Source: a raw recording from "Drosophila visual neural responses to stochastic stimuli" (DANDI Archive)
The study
The authors altered ion channel expression in single cell types of the fly's motion-detection circuit, to ask how the timing of excitatory and inhibitory inputs sets the speed tuning of motion detection. Direction-selective T4 cells receive excitation from Mi1 and Tm3, and inhibition from Mi4 and CT1.

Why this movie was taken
It is one recording of many, collected to measure visual responses of circuit neurons in control and manipulated flies; it was not chosen for what it shows. A living female Drosophila overexpressing the potassium channel slowpoke in Mi1 was imaged by two-photon microscopy (930 nm excitation) in the optic lobe. The single grey panel shows GCaMP6f fluorescence in Mi1 axons, brighter as calcium rises. The session used visual stimuli, but what was shown during this clip is not stored. The clip covers raw frames 7241-8020 of 11577, four averaged per frame: 195 frames, 0-59.69 s, about 0.31 s apart at the stated 13 Hz (a header saying 3 Hz is taken as an error). Frames appear already motion-corrected; 29 strongly shifted raw frames were moved back, so black margins and jumps may appear. Smoothing 1 px, fixed contrast, no bleaching correction, scale unrecorded. Horizontal stripes or uniform flicker are probably stray stimulus light.

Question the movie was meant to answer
Does calcium in the Mi1 axons of this fly change over time during the session, and if so where, when and how fast?

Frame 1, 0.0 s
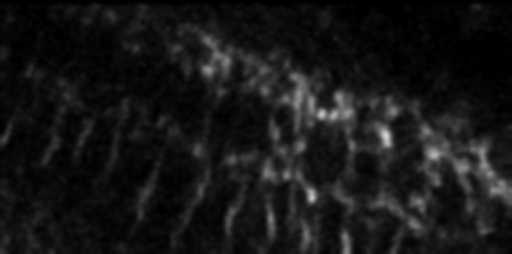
Mi1 is a columnar neuron of the medulla, repeated once per visual column, so each cell reports brightness at one point in the fly's view. From other work, photoreceptors drive L1, whose glutamate inhibits Mi1; when light rises, L1 releases less, Mi1 depolarises, calcium enters its terminals, and acetylcholine excites T4 dendrites in medulla layer M10. T4 compares this input with Tm3 excitation and with Mi4 and CT1 inhibition, so Mi1's timing matters. Slowpoke is a calcium-activated potassium channel; extra copies would probably repolarise Mi1 sooner and shorten its responses, though one fly without a control cannot show that.

The frame shows this columnar layout: thin, roughly parallel neurites run into an oblique band of knotted, varicose arbors, probably a synaptic layer, with a second patchy tier beneath it in the central columns. Which medulla layers these are cannot be settled from the image alone.

GCaMP6f is uneven now. A few varicosities in the central and neighbouring columns stand out, while neurites at the far end of the row are faint. That could reflect calcium, but also indicator level, arbor thickness or the focal plane, so this frame serves only as a baseline for later changes.

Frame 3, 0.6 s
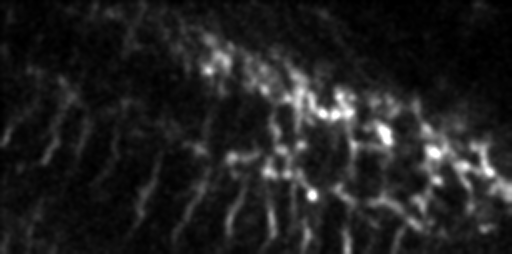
Calcium is probably rising in the Mi1 terminals across the imaged columns. GCaMP6f climbs by 0.3 s almost everywhere, and the curved chain of central boutons gains as much again by 0.6 s, when it is about 70% brighter than at the start. The thin neurites at the far, dim end also join in, brightening by about 40% in the first step and then levelling off. A rise shared by every column but differing in size and timing argues against a simple change in illumination or detector gain, and the array keeps its position and arrangement, which argues against a focus shift as the main cause.

The likely cause is depolarisation opening voltage-gated calcium channels, with the largest gains in boutons, where release sites are concentrated. Many columns rising together would fit brightening over a broad patch of the fly's view, or a shared change in state; the stimulus is unknown. If this is a true response, extra slowpoke has not abolished calcium entry. Whether it hastens the fall needs the decay, and a control fly.

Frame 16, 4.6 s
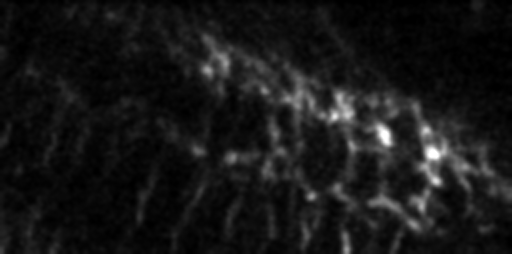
Calcium in the Mi1 terminals probably sags, recovers and falls again, so the early rise looks like part of a fluctuation. In the curved chain of central boutons, GCaMP6f declines by about 40% between 0.6 and 2.5 s, returns to roughly its first peak by 4.3 s, and drops by nearly a third by 4.6 s. The ovoid and large boutons sag less and recover to slightly above their first peak. The same boutons return in the same places, which argues against a lasting focus shift.

The columns do not move in step. The round lower-tier bouton recovers only partly, and the outermost column, high at first, never regains its peak. The thin neurites at the dim end keep most of their signal through the first sag but fade ahead of the ovoid bouton from 4.3 s, when the large bouton is still near the display ceiling. That fits column-by-column drive, with L1 inhibition returning as local light falls.

The first sag takes about two seconds, slower than GCaMP6f itself, so it probably follows slowly changing drive. The last drop takes only one or two frames, where the indicator's own decay matters, so neither isolates faster repolarisation by slowpoke.

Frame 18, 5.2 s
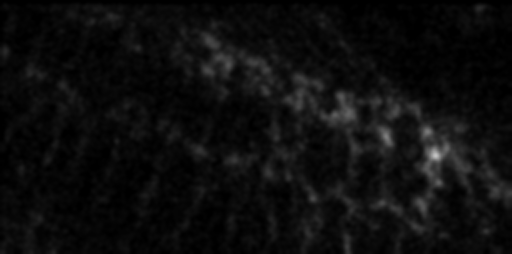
Calcium probably falls across the whole imaged set of Mi1 terminals, now including the boutons that had stayed high at 4.6 s. Both tiers and the connecting neurites are dimmer by 4.9 s and dimmer still by 5.2 s, with the array in the same position and the same arrangement recoverable under the noise, which suits falling calcium better than a new focal plane. The blur of fine processes at 5.2 s is no more than expected from a weak signal.

The fall is shared but staggered. The thin dim-end neurites and the outermost column are half down near 4.5 s, the curved chain and ovoid bouton near 4.8 s, and the large bouton only near 5.0 s. A widespread light decrement could do this: L1 would release more glutamate, Mi1 would hyperpolarise, and its calcium channels would close. A shared change in state is also possible. The large bouton remains brightest but has left the display ceiling by 5.2 s, so its decline is now visible. The ovoid bouton loses about two-thirds of its response by 4.9 s, too close to GCaMP6f's own decay to reveal slowpoke's effect.

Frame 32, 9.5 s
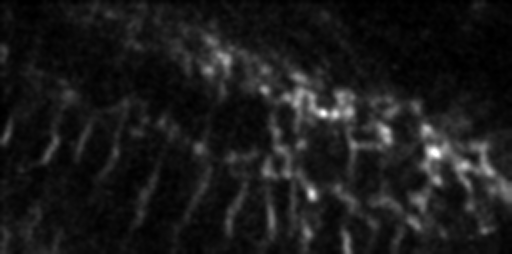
Calcium in the Mi1 terminals probably sinks to a low level and then rebounds across nearly the whole row of columns. From 5.8 to 8.9 s, GCaMP6f fades gradually, until even the brightest bouton is dim. This tail takes seconds, longer than GCaMP6f's own decay, so it probably reflects sustained low drive or slow calcium removal. The rebound is fast and in a definite order: thin neurites and the outermost column are most of the way up by 9.2 s, while the curved chain, ovoid and large boutons make most of their gain between 9.2 and 9.5 s.

A shared light increment could release many Mi1 cells from L1's glutamate inhibition almost at once; a change in state could also do it. Tissue-free areas barely change, which argues against stray light. Averaged over the dim seconds, the same boutons and neurites stand in the same places as before and after, so a change of plane is not needed to explain the jump. If the rise is calcium, extra slowpoke still permits rapid entry; its effect on timing remains untested.

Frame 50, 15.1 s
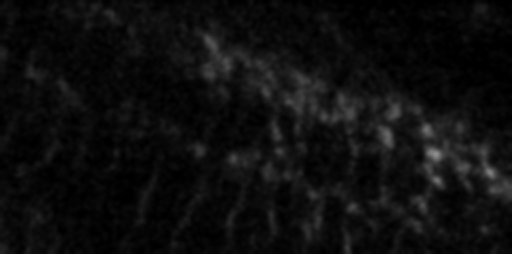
Mi1 terminals probably hold raised calcium for about five seconds, with brief dips near 10.8 and 12.3 s, before losing most of their GCaMP6f signal by 15.1 s. The 10.8 s dip takes a fifth to a third of the signal from nearly every column at once and is over within a frame or two, so much of the fluctuation is shared drive. Other changes differ between boutons: the ovoid bouton gains until about 11.7 s, while a round lower-tier bouton, bright at 9.5-9.8 s, declines through the plateau. After the second dip, central boutons recover only partly, and dim-end neurites return fully for one frame near 13.5 s before fading again. Such differences suit separate local light adding to a common signal.

The last drop is half complete in almost every column near 14.4-14.5 s. The array has moved little by 15.1 s, and the ovoid bouton and its side branch dim together much as the other fine processes do, so calcium loss after a light decrement, with returning L1 inhibition, is the simplest reading. The first half of the fall occupies one or two frames, close to GCaMP6f's own decay, so slowpoke's effect cannot be read here.

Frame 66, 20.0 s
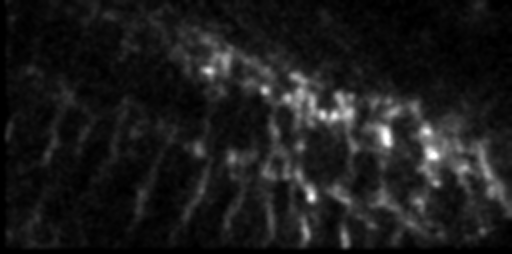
Mi1 terminals stay dim for about four seconds, then brighten across nearly the whole row within 0.9 s, between 19.1 and 20.0 s. Boutons of both tiers rise most, including the ovoid bouton and a lower-tier bouton barely visible before, while neurites at the dim end also more than double, from a low start.

The dim phase combines low signal with a changed plane. Near 15.7 s the outermost column briefly brightens while the rest fade, and from then until 19.1 s the bouton above the ovoid one outshines it, which suggests that tissue moved out of plane. Bouton-specific calcium cannot be read through that swap. Low calcium nevertheless remains likely, because neurites and boutons are faint throughout the array, including where the arrangement stays recognisable.

The rise is better evidence than the dim phase: at 19.4 s GCaMP6f is already climbing across the row while the swapped pattern persists, and only by 20.0 s is the ovoid bouton clearly the brighter, with its side branch still faint. Calcium entry therefore probably began before the plane had fully returned, and refocusing added to the later gain. A shared light increment relieving L1 inhibition, or a change in state, could drive it. Two rebounds about ten seconds apart hint at a repeating stimulus but cannot establish one.

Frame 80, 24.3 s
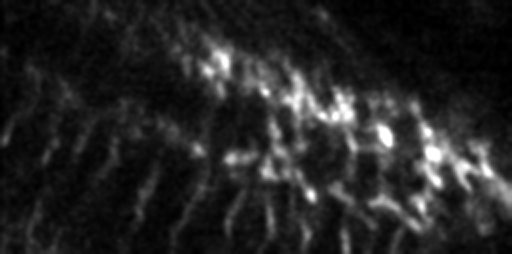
Mi1 terminals probably keep raised calcium after the rebound, dip, and climb to a higher level. At 21.2 s GCaMP6f falls briefly in most columns, including the ovoid bouton and the thin dim-end neurites, so a shared loss of drive is likely. The ovoid bouton is back by 21.5 s, but the curved chain of the central columns stays low until 22.2 s and then jumps within 0.6 s, ending by 24.3 s about a fifth above its 20.3 s level. The round lower-tier bouton makes a similar sag and return.

The columns therefore part company after a common dip. The outermost column climbs through it, and a branched lower-tier process near the ovoid bouton strengthens from 21.5 s, while dim-end neurites gain only a little. Separate local light inputs, each relieving or restoring L1's inhibition on top of a common change, could explain this. A uniform change in gain could not.

The arrangement of both tiers holds from 20.3 s onward, so most of this rise and fall is probably calcium. The ovoid and large boutons reach the display ceiling, hiding further rises in their cores.

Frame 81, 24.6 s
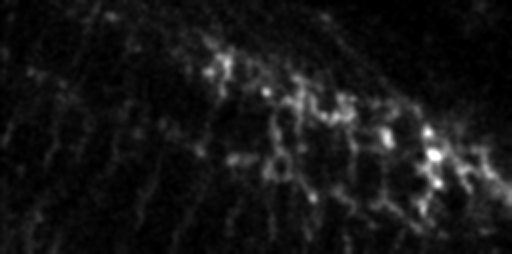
Mi1 terminals abruptly lose much of their GCaMP6f signal across nearly the whole row within 0.3 s, so calcium is probably falling. The curved chain dims by almost half, and the lower-tier boutons and thin neurites by about half, but they keep their arrangement; the lower-tier ring and its dark core, also clear at 23.7-24.0 s, are sharp again. The ovoid bouton drops below the display ceiling. The large bouton in the next column loses only about a fifth, and the smaller boutons beside it about a quarter, so that column lags.

A shared light decrement could restore L1's glutamate inhibition, hyperpolarise many Mi1 cells and close their calcium channels. Because the tissue holds its place, a change of plane is not needed to explain a loss this widespread. Its speed fits the indicator: GCaMP6f-class signals decay at about 1-5 per second at 20 °C (PMC5138832), so one frame can carry such a drop. The same limit means that the speed cannot be credited to slowpoke.

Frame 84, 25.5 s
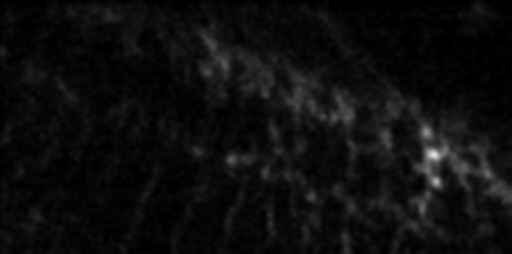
Mi1 terminals keep losing GCaMP6f signal after the abrupt drop, so calcium is probably still falling. The ovoid bouton dims in every frame while its side branch stays traceable to 25.2 s, and the curved chain fades with its arrangement kept, which favours calcium leaving the boutons over defocus. Renewed L1 inhibition after a light decrement could keep calcium channels closed while pumps and exchangers clear the calcium.

The large bouton's column clearly lags. The chain and ovoid bouton were half down near 24.6 s, but the boutons just above and below the large one reach that point near 25.1-25.2 s, and the large bouton itself near 25.4 s. Its core is clipped until 25.2 s, yet its flanks and those smaller neighbours show the delay too, so saturation alone does not make it. Later local light loss, slower calcium clearance or more indicator binding calcium could.

The haze at 25.5 s is about what so weak a signal would give. The decline nevertheless mixes indicator decay with unknown drive, so it gives no clean measure of slowpoke's effect.

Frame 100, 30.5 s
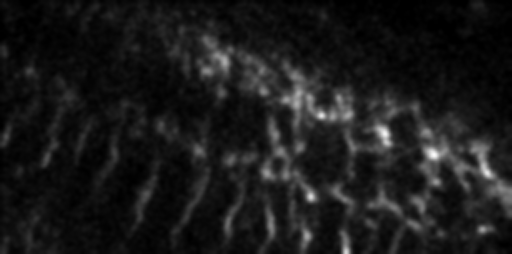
Mi1 terminals probably stay at low calcium for about three seconds, then regain it across almost the whole row between 28.9 and 30.5 s. GCaMP6f returns in stages: thin neurites toward the dim end begin to show by 28.9 s, and the outermost column on the brighter side climbs at 29.2 s and reaches most of its height by 29.5 s. The curved chain, ovoid and large boutons rise partway by 29.5 s, pause until 30.2 s, and then gain by about half to three-quarters in one frame.

Calcium is well supported here, because the bouton chain and the lower-tier ring are already faintly traceable while dim and brighten in place, and a focus change would not readily produce two separate steps with the outermost column leading. Local light arriving at different columns at different times, each increment relieving L1 inhibition, could.

High phases now begin near 9.2, 19.4 and 29.2 s, so a stimulus cycle of roughly ten seconds is plausible. A change in behavioural state could recur too. The staged rise is slower than GCaMP6f itself, but without stimulus timing it says nothing about slowpoke.

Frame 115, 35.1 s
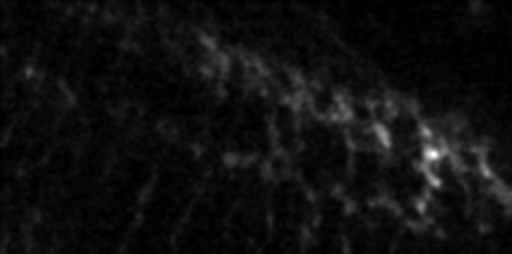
Mi1 terminals probably hold raised calcium for about four seconds, then lose it across nearly the whole row between 34.5 and 35.1 s. The plateau is uneven: after a shared high near 33.2 s, the curved chain and ovoid bouton lose more than a quarter of their signal by 33.8 s and regain it by 34.2 s, with the ovoid bouton at the display ceiling at both peaks. A small round lower-tier bouton peaks at 31.4 s and does not quite return, so local inputs probably differ too.

The final fall is staggered, as at 5 s. Thin neurites lead, many half down by about 34.5-34.8 s; the chain and ovoid bouton follow near 34.9 s; the large bouton is half down only near 35.7 s. By then its core is below the display ceiling, so this lag is real rather than hidden by saturation. The bouton chain and the ovoid bouton with its side branch remain faintly in place, favouring calcium loss over a changed plane.

Falls near 4.8, 14.4, 24.7 and 34.9 s now match the spacing of the rises, strengthening the idea of alternating high-drive and low-drive phases of about five seconds, with L1 inhibition returning at each change. Why one column recovers from each more slowly is open.

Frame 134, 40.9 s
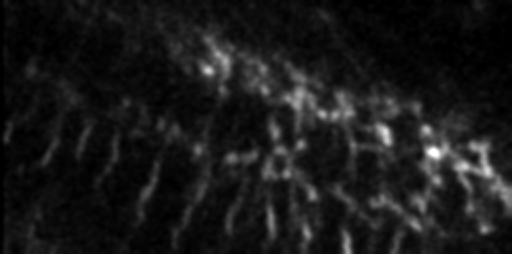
Mi1 terminals probably sink to low calcium over about four seconds, then regain it across the whole row within roughly two. The large bouton outlasts the ovoid one, still standing out at 36.0 s when it is below the display ceiling, and fades almost completely by 39.1 s, more slowly than GCaMP6f alone would impose. Slow calcium clearance or residual local drive could explain this; averaged over these dim seconds the array keeps its arrangement, so defocus is not needed.

The rise again comes in two stages. At 39.4 s, within one frame, thin neurites at the dim end, boutons of both tiers and the outermost column all brighten, and then hold nearly level until 40.3 s. By 40.9 s the large bouton has gained by more than half and the ovoid bouton and lower-tier ring have climbed further, but thin neurites gain as well, so the second stage is not confined to varicosities. The first stage could be a general increment in drive and the second a further local or shared one.

A fourth rise, about ten seconds after the third, strengthens the case for a repeating stimulus relieving L1 inhibition, while slowpoke's effect remains untested.

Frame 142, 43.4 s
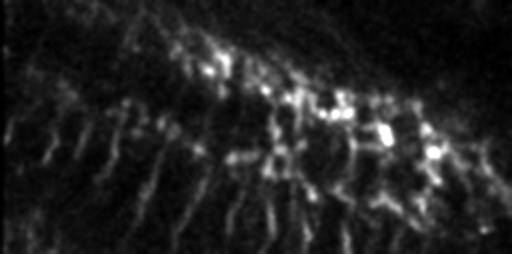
Mi1 terminals dip in calcium, probably, early in the bright phase and then climb well above their earlier level. GCaMP6f sags across the row at 41.2-41.5 s, exceeds its 40.9 s level by 41.8 s, and slips back a little by 42.5 s, when boutons and thin neurites also look smeared, so brief movement may add to that second, smaller dip. The strong rise comes between 42.5 and 43.4 s. Dim-end neurites take part until 43.1 s, gaining by more than half, and then stop, while the curved bouton chain and ovoid bouton go on brightening in place to the display ceiling at 43.4 s. A gain confined to the boutons in a plane that looks unchanged is good evidence for calcium entry there.

The outermost column does the opposite, losing about a quarter of its signal between 42.5 and 43.4 s while the central boutons rise. Different local light, hence different L1 inhibition, could explain this.

Dips of this kind also punctuated the earlier bright phases, at no fixed delay after each onset. That suggests irregularly changing drive within a bright phase, rather than a steady increment or a fixed adaptation. Slowpoke's effect on this timing cannot be read without the stimulus and a control.

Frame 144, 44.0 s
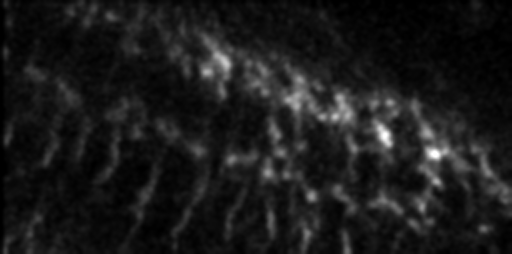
Calcium in the Mi1 terminals probably starts falling almost as soon as it peaked. By 43.7 s GCaMP6f in the curved bouton chain is down by about an eighth, and lower-tier boutons by somewhat more, while the ovoid bouton's side branch and the lower-tier ring keep their shape, as expected if calcium channels close and pumps clear the boutons. The ovoid and large boutons are still clipped in their cores, but their flanks dim by about a tenth, so they probably share the decline. Thin dim-end neurites have not yet fallen.

By 44.0 s every column joins in: the chain has lost about a third of its peak, the ovoid bouton a little less, the large bouton a quarter, and the dim-end neurites begin to fade. The array stays in place and its arrangement persists, so calcium loss accounts for this step without a change of plane.

This fall comes a little over nine seconds after the last, slightly early for a ten-second cycle. It could be returning L1 inhibition at a light decrement, or another dip within the bright phase; only whether calcium stays low can separate these.

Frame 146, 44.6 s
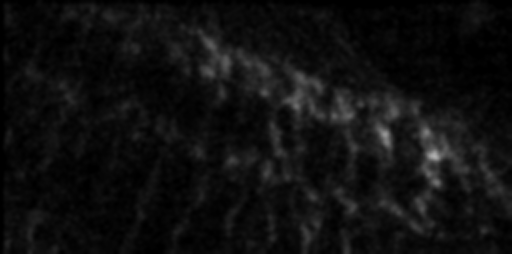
Mi1 terminals keep losing calcium, probably, which favours the end of the bright phase over another brief dip, though only sustained low signal would confirm it. By 44.3 s GCaMP6f dims further across the row while the curved bouton chain, the round lower-tier bouton and the ovoid bouton with its side branch keep their arrangement. Renewed L1 inhibition closing calcium channels would fit.

By 44.6 s the chain has fallen to about a third of its 43.4 s level, and the dim-end neurites, which had still been bright at 43.7 s, nearly vanish into noise. The blur of the round bouton and side branch is what a signal this weak would give, since the array has not shifted and brighter structures remain where they were. The fall is therefore readable as calcium, unlike the dim phase near 16-19 s.

The large bouton and those below it in its column again hold signal best, though the lag is smaller than at 24.6 or 35.1 s. Stronger local drive, slower clearance or more indicator could cause it. Most columns lose half their response close to 44.1-44.4 s, about as fast as GCaMP6f allows, so the decay cannot reveal slowpoke's effect.

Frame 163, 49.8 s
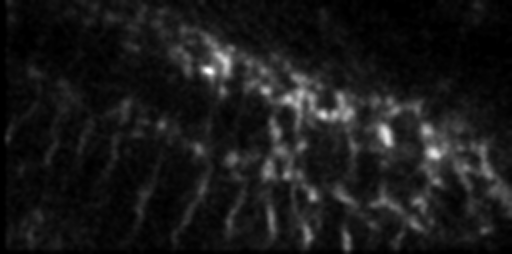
Mi1 terminals probably stay at low calcium for about four seconds, confirming that the fall near 44 s ended the bright phase, then regain it across the whole row between 48.9 and 49.8 s. The outermost column again departs from the rest: its GCaMP6f strengthens by 45.5 s, when the ovoid and large boutons are dimming, and fades by 47.4 s. Local light could keep that column less inhibited by L1, though a tilt could do the same.

The curved bouton chain and lower-tier boutons are faintly traceable at 48.9 s and brighten in place, the chain and ovoid bouton nearing the display ceiling, which favours calcium entry. Dim-end neurites also return and sharpen, so refocusing probably adds to the jump.

This fifth rise keeps the roughly ten-second spacing although the preceding fall came early, which suits a repeating light increment. Stimulus-locked movement remains possible, and slowpoke's effect on timing remains untested.

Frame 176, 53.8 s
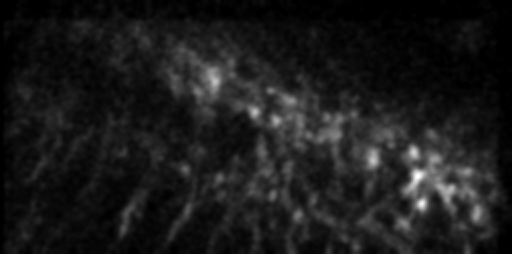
Mi1 terminals probably pass through two calcium dips within the bright phase and recover, before movement takes over. GCaMP6f falls in most columns at 51.7 s, partly returns at 52.0 s, and drops more deeply at 52.3 s, with the arrangement of boutons intact. The ovoid and large boutons and the dim-end neurites are up again by 52.6 s, but the curved chain and the round lower-tier bouton recover fully only by 52.9 s. That staggered recovery in place favours calcium entry, perhaps as local light relieves L1 inhibition at slightly different times in different columns.

Dips lasting a few tenths of a second and shared by most columns have now occurred in every bright phase, though not at a fixed delay from its onset. They suit drive that changes irregularly within each phase better than adaptation to one steady increment.

By 53.8 s the tissue has clearly moved: the chain blurs, neurites change outline and the large bouton gives way to a branched, bright cluster. The signal is still high overall, so this is a change in what is imaged rather than the end of the bright phase, and the dimming of single boutons cannot be read as calcium decay or as an effect of slowpoke.

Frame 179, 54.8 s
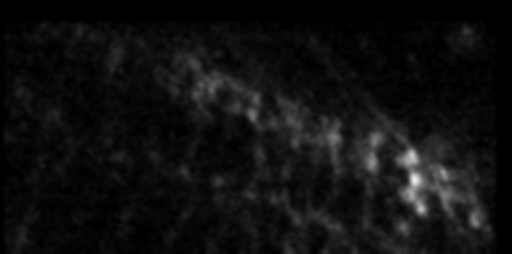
Mi1 terminals probably begin a sixth fall in calcium here, about ten seconds after the last, seen in a displaced plane. At 54.2 s fine processes are sharp again and the large bouton's cluster and the ovoid bouton are at the display ceiling, but the array has not returned: an oblique process now runs clearly into the cluster, and the chain and lower tier differ from before. Part of the blur at 53.8 s was probably the movement itself.

GCaMP6f then drops across the row by 54.5 s and again by 54.8 s, while the displaced view holds steady. The curved bouton chain loses over 40%, the ovoid bouton a similar share, and the cluster about a third, all in place, which suits channel closure under renewed L1 inhibition. Thin neurites again fade first and the large bouton's column last, the same order as at 5 and 35 s. That order in a different plane argues that it belongs to the cells rather than to focus.

The small bouton above the ovoid one comes to match it because this plane shows it better, as it did during the dim phase near 16-19 s. The recurring timing strengthens the case for repeated loss of visual drive, and slowpoke's effect on decay remains unreadable.

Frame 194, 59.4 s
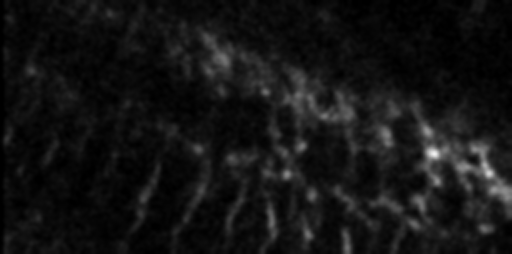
Mi1 terminals probably sink to low calcium over about three seconds, then begin to regain it across almost the whole row, mostly between 59.1 and 59.4 s. The large bouton's cluster again fades late, dimming in place by 55.4 s. Its change of outline at 56.0-56.3 s comes with a sudden return of the tissue toward its earlier position, blurred during the move, so its calcium cannot be followed across that moment. Until about 57.2 s the bouton above the ovoid one still outshines it, so the original plane is recovered only gradually, by about 58 s.

The rise is better evidence, because the array is back in place before it starts. The branched process in the outermost column and the bouton beside it are already faintly traceable at 57.8-58.5 s and brighten with that arrangement kept, as calcium entry would do. By 59.4 s the outermost column and large bouton have roughly doubled, whereas the curved chain and ovoid bouton recover only modestly and dim-end neurites have barely begun. This resembles the staged rises near 29 and 39 s, in which the outermost column led, so unequal drive to the columns is a likely reason.

This sixth rise keeps the roughly ten-second spacing, supporting repeated relief from L1 inhibition, while slowpoke's effect remains untested.

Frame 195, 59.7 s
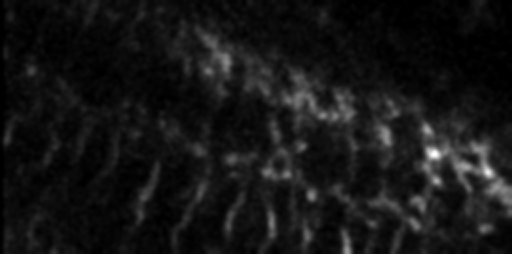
Mi1 terminals probably go on gaining calcium, more slowly than in the previous step. GCaMP6f rises in both tiers: the curved chain and ovoid bouton gain a little over a tenth, the lower-tier ring and round bouton about a fifth, and the thin dim-end neurites, which had barely begun, about a quarter, while the outermost column and the large bouton's cluster gain only a few percent. The columns that led the rise are levelling off and the others are catching up, as the staged rises near 29 and 39 s did. The ring closing around its dark core and the chain resolving into separate boutons fit a stronger signal, though slight refocusing may help. The sixth rise is therefore still under way when the movie ends.

Over the minute, Mi1 calcium probably rises and falls about every ten seconds, with smaller, irregular changes inside each high phase, as a repeated visual stimulus relieving L1 inhibition would predict. Movement is clear only near 16-19 and 54-57 s and does not account for the other transitions. A change in behavioural state remains possible, and slowpoke's effect needs stimulus timing and control flies.

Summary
Mi1 is a columnar medulla neuron. From other work, L1 activity hyperpolarises Mi1 and lowers its calcium (PMC6079023), so brightening, which quiets L1, depolarises Mi1; calcium enters its boutons and acetylcholine excites T4. GABAergic and parallel inputs also shape such ON responses (PMC6845231).

Here GCaMP6f rises and falls across the Mi1 array about every ten seconds, with high phases of about five seconds two to three and a half times brighter than the low ones. After the opening rise, terminals begin to brighten near 9.2, 19.4, 29.2, 39.4, 49.2 and 59.4 s, and are half down near 4.8, 14.4, 24.7, 34.9, 44.2 and 54.5 s. Inside each high phase the signal fluctuates irregularly over tenths of a second to seconds, mostly in all columns together.

Repeated visual drive relieving L1 inhibition would probably produce this. The stimulus of this clip is unknown; the dataset used stochastic stimuli, so a flickering period alternating with a blank one is a possibility. Extra slowpoke has probably not abolished calcium entry, but its effect on timing cannot be read here.

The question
Yes, very probably. Mi1 calcium changes in boutons of both tiers and also in the thin neurites at the dim end, which roughly double. GCaMP6f rises over 0.3-2 s, in some cycles in two stages with the outermost column leading. It loses half its response within about 0.3-1 s, close to the indicator's own limit, and then declines slowly for seconds.

Movement does not explain the rhythm. Apart from two episodes, the array stays in place, and the averaged dim-phase pattern matches the bright one (correlation about 0.9); single dim frames look hazy as expected from weak signal. The episodes are a changed plane at about 16-19 s and a displacement at 53.8-56 s, recovering until about 58 s, with a smaller shift possible near 48-49 s. Tissue-free areas hardly change, so stray light is not the cause. A second fly of the same genotype shows the same ten-second cycle. A control clip shows mainly shorter fluctuations and only a weak ten-second component, but its stimulus is also unknown, so the two cannot be compared.

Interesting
1. Mi1 signals fluctuate within each high phase, with dips at, for example, 10.8, 12.3, 21.2, 31.7, 33.5, 41.2 and 52.3 s. Their delay from onset varies, so irregular visual drive is likelier than a fixed adaptation. The dips are real to moderate-to-high confidence; brief movement may add to some, and their cause is unknown. Aligning them to stimulus records, with a calcium-insensitive red marker, would test it.

2. The falls are usually ordered: thin neurites early, the central chain next, the large bouton's column last. The large bouton trails the chain by 0.2-0.3 s in four falls and by 0.8-0.9 s at 24.6 and 35 s. Its unsaturated signal also shows the delay, so the lag is likely real; whether it reflects slower clearance, later local light or more indicator is unknown. Receptive-field mapping, unsaturated imaging and a ratiometric indicator would separate these.

3. The outermost column often follows its own course, leading the rises near 29 and 59 s, and dimming at 43.1-43.4 s while central boutons peak. Separate receptive fields are a moderately likely reason, though tilt of the imaging plane could contribute. Presenting local spots while imaging a small volume would test this.

